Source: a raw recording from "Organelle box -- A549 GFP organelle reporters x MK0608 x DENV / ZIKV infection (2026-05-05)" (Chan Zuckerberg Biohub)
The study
Live A549 human lung adenocarcinoma cells carrying a GFP organelle marker and an mCherry virus reporter are imaged every 6 h on a spinning-disk confocal, with or without dengue or Zika virus, and with the viral replication inhibitor MK-0608 or its solvent DMSO.

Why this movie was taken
It is one of 15 fields of Zika-infected, DMSO-treated cells with this marker; uninfected wells with DMSO or MK-0608 are the comparisons. Nobody chose it for what it shows. Top left: GFP-SEC61B (endoplasmic reticulum), a maximum projection that may miss part of the cells' depth. Top right: label-free phase, one plane. Bottom left: mCherry pAL17, a Zika translocation sensor; from general knowledge, not the record, such sensors are ER-anchored and are designed to enter the nucleus when cut by the viral protease. Bottom right: merge, GFP green, mCherry magenta. Four frames at 0, 6, 12 and 18 h after the first; filming began a few hours after virus was added, exact delay and dose not given. 0.353 µm per pixel. Contrast is fixed, gamma 0.7; bright parts can saturate. Bleaching, drift and focus are uncorrected, and cells can move, divide or detach unseen between frames.

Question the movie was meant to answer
Do the ER marker, the sensor's location and cell appearance change over 18 h in the Zika-infected well, and if so when and in which cells?

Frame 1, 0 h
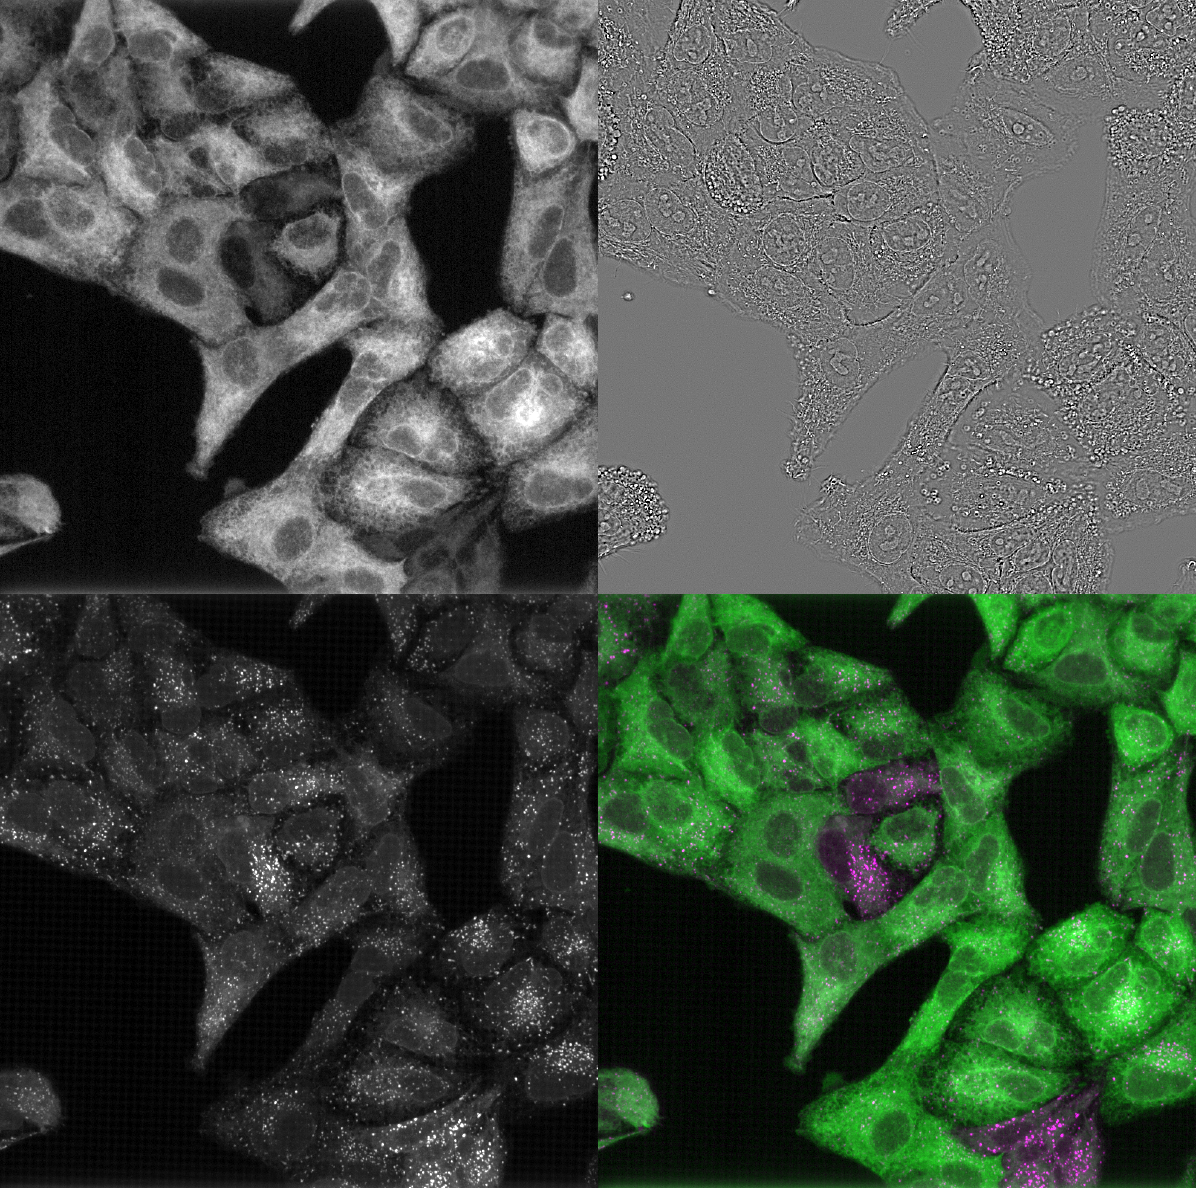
These A549 epithelial cells run a secretory system whose hub is the ER, a membrane network continuous with the nuclear envelope. SEC61B belongs to the translocon that threads new proteins into that membrane. Zika depends on the same membrane: from other work, its genome is translated there into a polyprotein, which host proteases and viral NS2B-NS3 cut, and its RNA is copied in pockets of remodelled ER. The sensor should report that protease by releasing mCherry into the nucleus, and DMSO leaves replication unblocked.

At this point the cells look as if infection has not yet visibly reorganised them. SEC61B fills most cells as a fine mesh, denser near the nucleus and thinning toward the edges, with nuclear rims outlining darker nuclei. No nucleus stands out with concentrated mCherry; the sensor is a weak cytoplasmic haze plus many puncta, probably lysosomal or aggregated mCherry rather than cleaved product. A few cells have little SEC61B but many bright puncta, most simply explained by uneven reporter expression. Phase shows mostly spread, adherent cells with clear nucleoli, some already packed with granules or vesicles. Virus may have entered, but a lack of nuclear signal cannot separate uninfected cells from those with too little protease yet.

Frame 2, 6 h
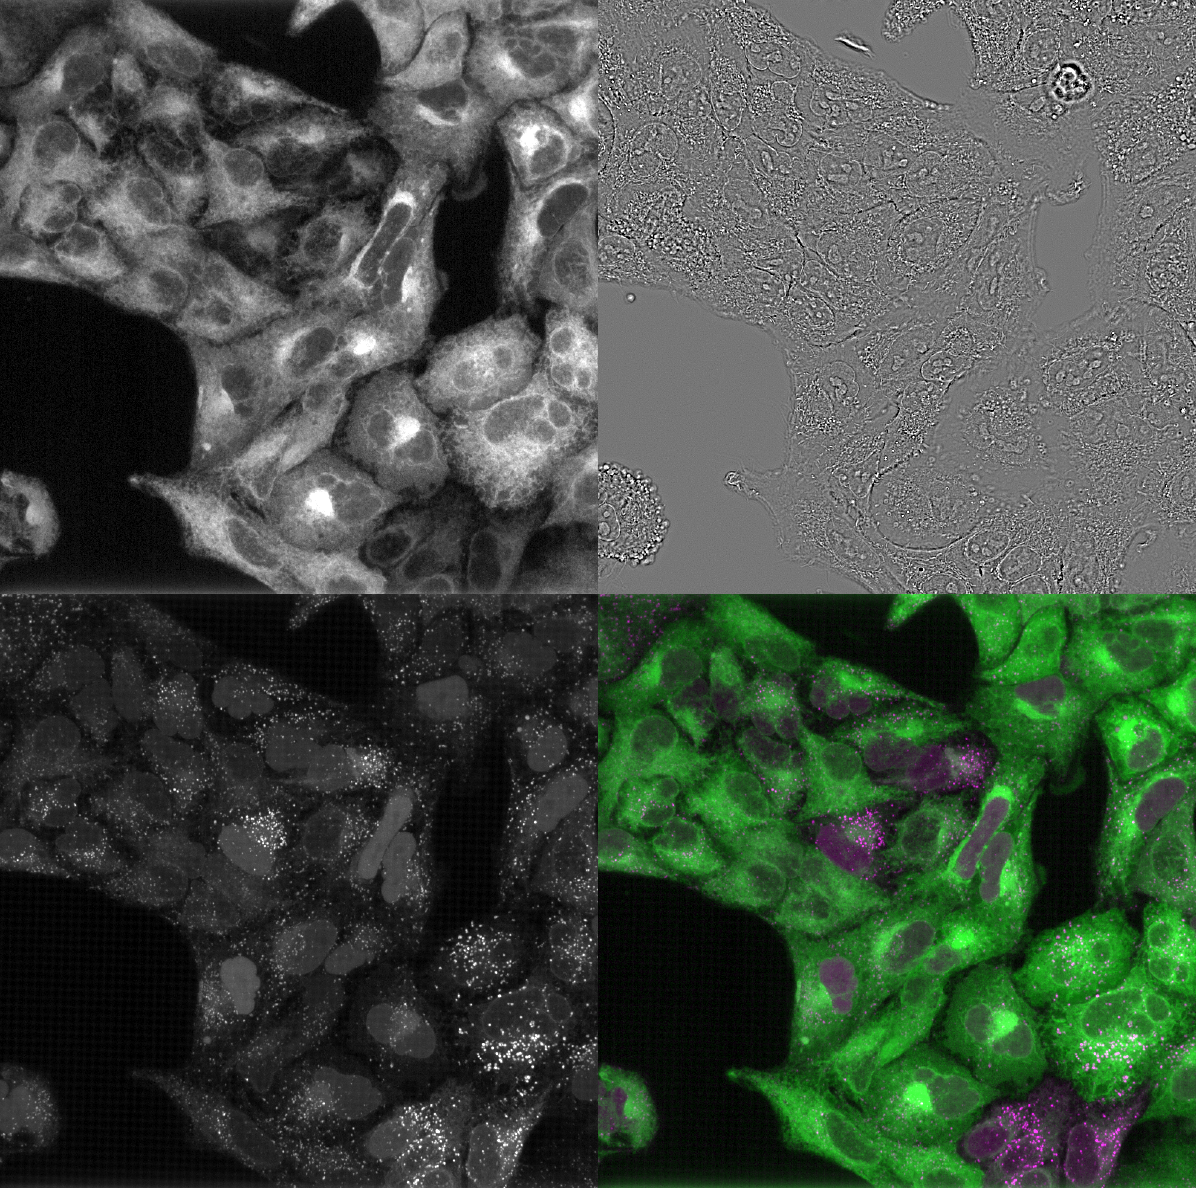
Zika protease has probably become active in a good share of the cells, and their ER is reorganising with it. Nuclei that were dark for the sensor now hold diffuse mCherry, as expected if NS2B-NS3 cuts it from its anchor. In many of these cells SEC61B has gathered into a dense mass against the nucleus, or a thick collar around an elongated one, while the outlying ER is dimmer and smoother. In other work, flaviviruses pull ER into similar perinuclear zones of replication and convoluted membrane; SEC61B alone cannot show whether RNA is being copied there.

The response is uneven. Neighbours with an open SEC61B mesh and heavy puncta show no clear nuclear mCherry, so they may be uninfected or at an earlier stage. Some SEC61B-poor cells have positive nuclei, so release is visible without a bright ER mass. Most cells stay spread, and the sheet has closed an internal gap, so remodelling precedes widespread cell loss.

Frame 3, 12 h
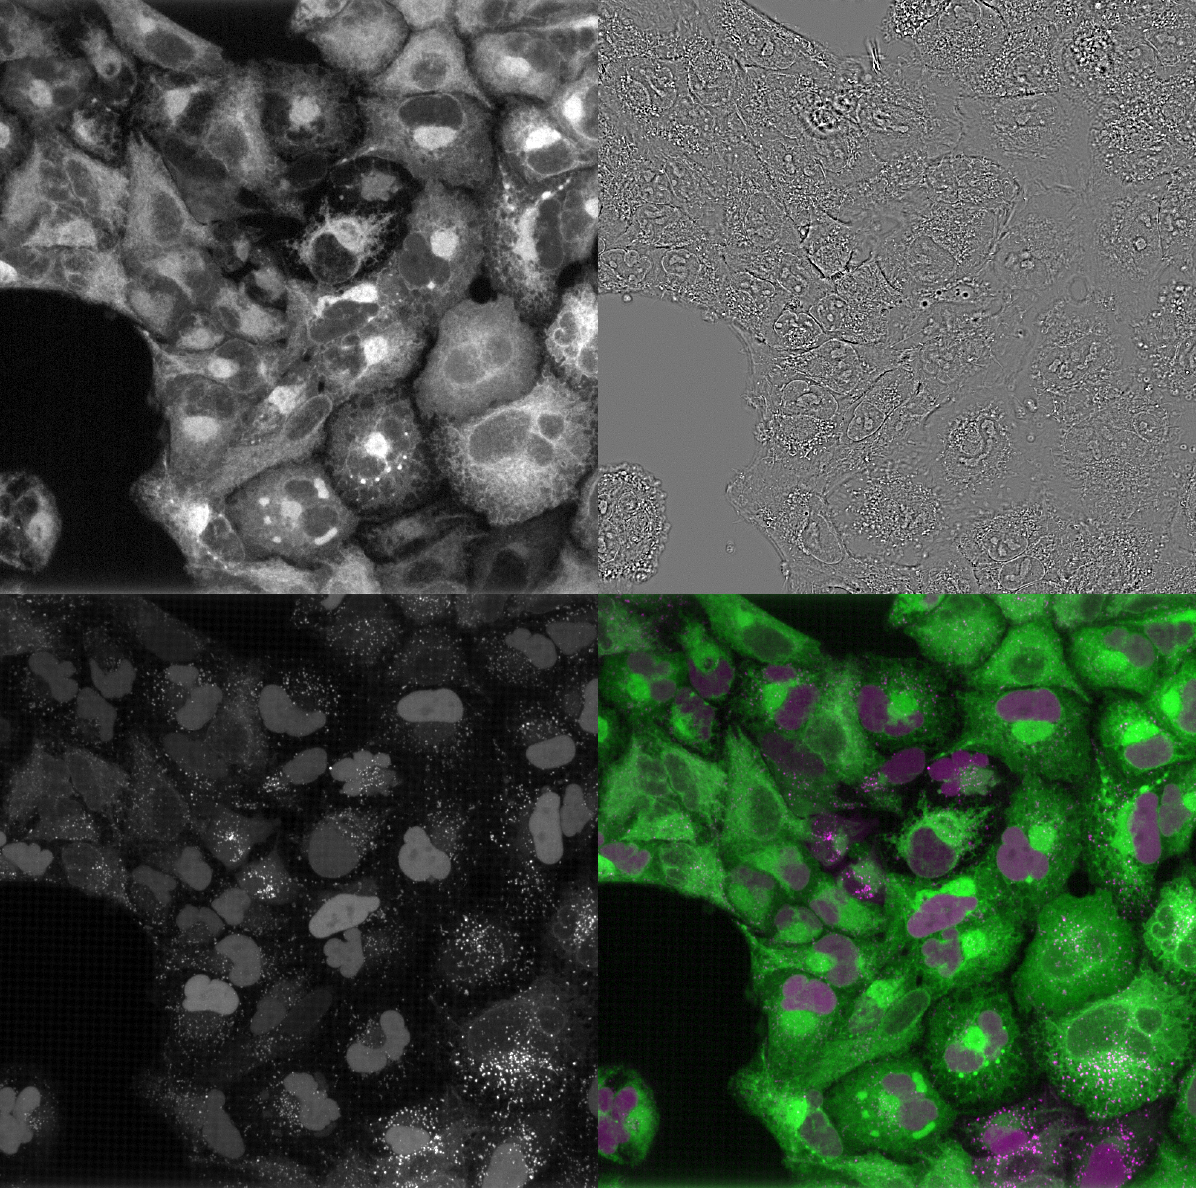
Zika protease activity appears to have spread to more cells, and its product is accumulating: many more nuclei than at 6 h hold strong, even mCherry, well above their cytoplasm. The sensor outside nuclei drains meanwhile: the cytoplasmic haze dims and puncta cover about a third less of the cell area, as expected if anchored sensor is cut faster than it is replaced. Uninfected wells lose only about a tenth of their puncta over the same interval, so bleaching alone does not explain it.

In most positive cells SEC61B has condensed from loose crescents into a compact mass beside the nucleus, often in the hollow of a kidney-shaped or lobed one. The mass may press on the nucleus, but uninfected A549 nuclei can also be lobed around ER. In other work on Zika-infected A549 cells, replication vesicles cluster on one side of the nucleus within vimentin and microtubule cages [PMC13288479], which could help shape both.

Consolidation is not uniform: one cell whose ER formed a single mass at 6 h now has several separate bodies, and its neighbour has small globules around a central one. These may be convoluted membrane or aggregated reporter.

The large multinucleate punctate cell and several spread neighbours keep open ER and dark nuclei, arguing against a field-wide drift. Another punctate cell also has dark nuclei, but its SEC61B has turned smooth, with little mesh left. Newly positive cells could be slower first infections or later ones. Most cells remain attached and have nearly closed a gap, so lysis is not yet widespread.

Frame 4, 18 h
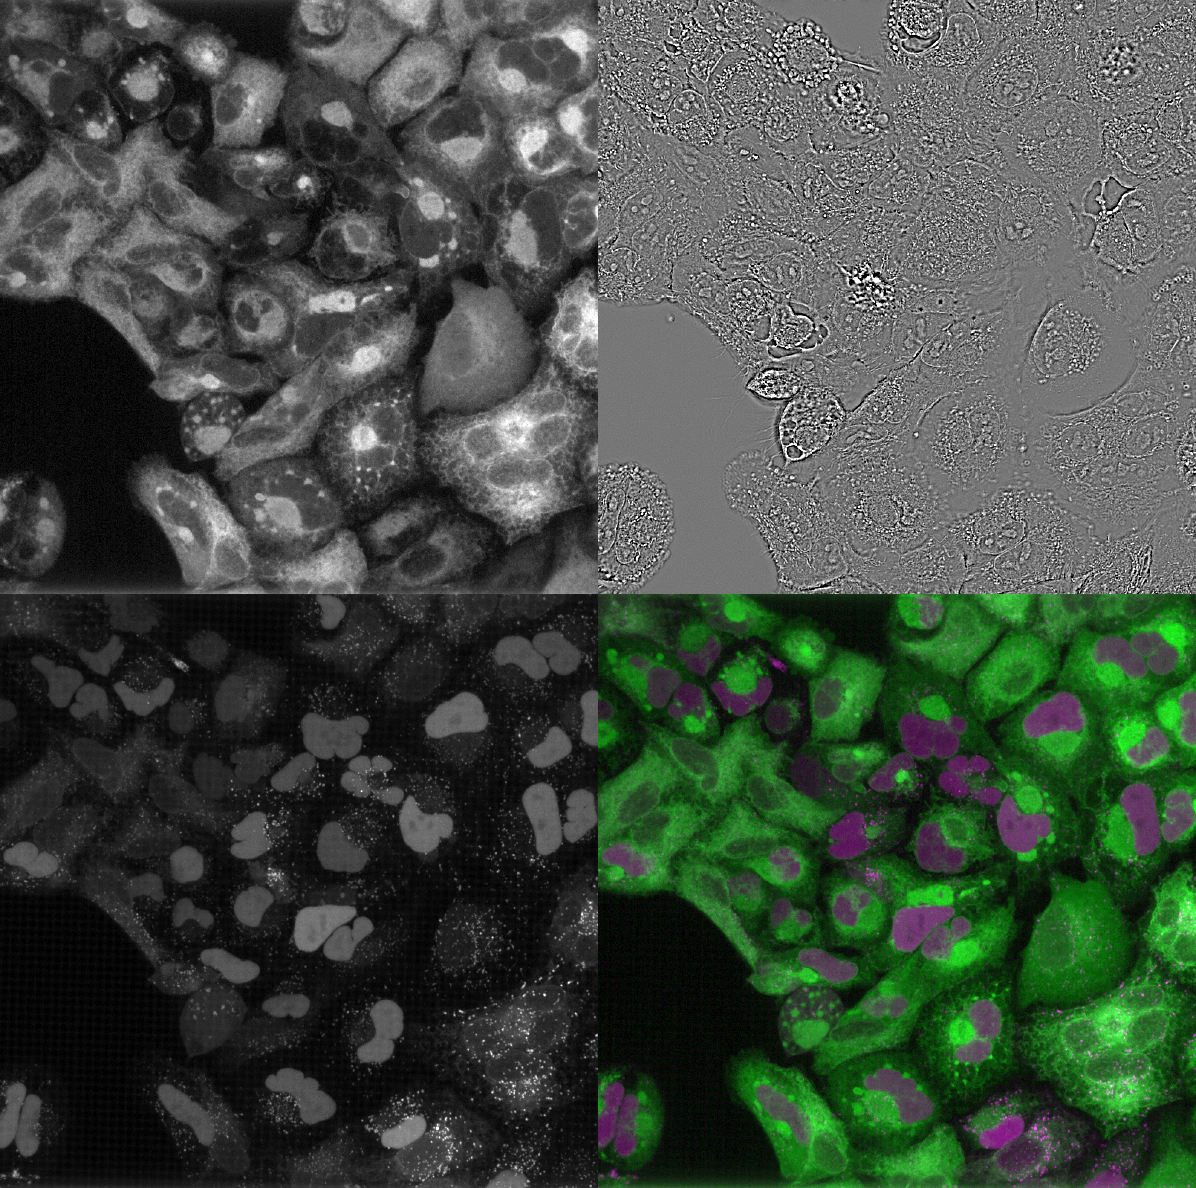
The response now advances mainly in cells already affected, with few new ones, and damage appears within the sheet. Most positive nuclei keep or slightly raise their mCherry while the sensor outside them fades further, so released product still dominates. Nuclei stay lobed around persistent SEC61B masses but, followed from 12 h, are on the whole no more lobed. ER bodies still rearrange: the cell with several bodies at 12 h now has one large mass with small satellites, so they probably fused. In other Zika work, ER clusters merge near the nucleus [PMC10754076]. Another cell's mass has gained a ring of globules.

At the gap edge, one cell has rounded up, probably one with a very bright nucleus at 12 h. It keeps a large SEC61B mass among scattered globules, but no nuclear rim is visible and faint mCherry fills the whole cell. Its nuclear envelope has probably failed as it dies; mitosis is less likely, as no chromosome-shaped gap shows. Phase shows several more rounded or blebbed cells, but most remain attached. Refractile clumps lying over the sheet were already present at 6 and 12 h, so they are not counted as new damage.

The large multinucleate punctate cell and a spread group still have dark nuclei and open ER: uninfected, resistant or delayed. The smooth neighbour also has a dark nucleus, but its SEC61B is now almost featureless and its granular body has drawn up inside a broad, clear margin. That change occurs without sensor release or an ER mass, so it may be shape change or loss of focus rather than Zika remodelling.

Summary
A549 cells fold and insert secretory and membrane proteins at the ER, the membrane Zika also uses for translation and, from other work, RNA replication. At 0 h the ER was an open SEC61B mesh and no nucleus clearly concentrated the sensor. By 6 h diffuse mCherry had entered a share of nuclei, consistent with viral protease freeing it from its anchor, and SEC61B had gathered into juxtanuclear masses or collars. By 12 h many more nuclei were strongly positive, the sensor outside nuclei was draining, and the masses were compact, often sitting in the hollow of a kidney-shaped or lobed nucleus. At 18 h few more nuclei had turned positive, those already bright stayed bright, lobing was about as marked as before, and ER masses had gained satellites or rearranged. A few cells had rounded or blebbed, yet most remained attached. A minority kept open ER and dark nuclei throughout. Viral takeover of the ER thus seems to precede widespread cell loss by many hours, with timing that differs between neighbours.

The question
Largely answered for this well. All three readouts change. Nuclear sensor and ER condensation are absent at 0 h, begin by 6 h and are widespread by 12 h: clearly positive nuclei, counted strictly, number about 8, 27 and 31 at 6, 12 and 18 h. Puncta cover falls from about 4.1 to 1.4% of cell area, against a loss of about a fifth in uninfected fields. General cell shape changes later, with rounding or blebbing in a few cells at 18 h. Sensor release and ER condensation mostly occur in the same cells, although SEC61B-poor cells show release without a bright mass. A large multinucleate punctate cell and a spread group near the gap stay largely unchanged, which argues against a field-wide artefact.

Comparison supports infection as the cause. A second field of the same well repeats the sequence, whereas two uninfected DMSO fields and one uninfected MK-0608 field show neither bright nuclei nor a rise in compact ER masses over 18 h. Infected cells given MK-0608 were not seen, so dependence on replication is untested, and fields of one well are not independent replicates. Six-hour gaps also hide exact onset and some cell identities.

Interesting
1. Nuclei are indented where ER masses sit. The mass may press on them, but uninfected A549 nuclei can also be kidney-shaped or lobed with ER in the hollow, so the mass may simply settle there. Published work disagrees about the cytoskeleton: early microtubule loss prevents one-sided clustering of Zika replication vesicles in A549 cells [PMC13288479], whereas movement and merging of ER clusters in Zika-infected HeLa cells did not need microtubules [PMC10754076]. Perturbing microtubules or vimentin after infection, imaging lamin and ER and scoring nuclear shape before and after, would separate these.

2. ER masses look dynamic: one cell goes from a single mass (6 h) to several bodies (12 h), then a large mass with satellites (18 h). The last step fits the merging of ER clusters seen in live Zika-infected cells [PMC10754076]; the first step, apparent splitting, does not follow that simple order. Rearrangement of aggregated reporter remains possible. I am moderately confident it is one cell. Imaging every few minutes, photobleaching, and correlative electron microscopy with dsRNA and NS3 staining would separate these.

3. A large multinucleate cell keeps dark nuclei and a clear ER mesh beside strongly positive neighbours, while the punctate cell next to it also stays dark but loses its visible mesh. They may have escaped infection, resisted it, or kept the sensor uncleaved in their abundant puncta. Puncta alone seem a weak explanation, because puncta-rich, SEC61B-poor cells do become positive. Confidence in the cause is low; staining for viral envelope, NS3 and interferon-response proteins, across many such cells, would test it.

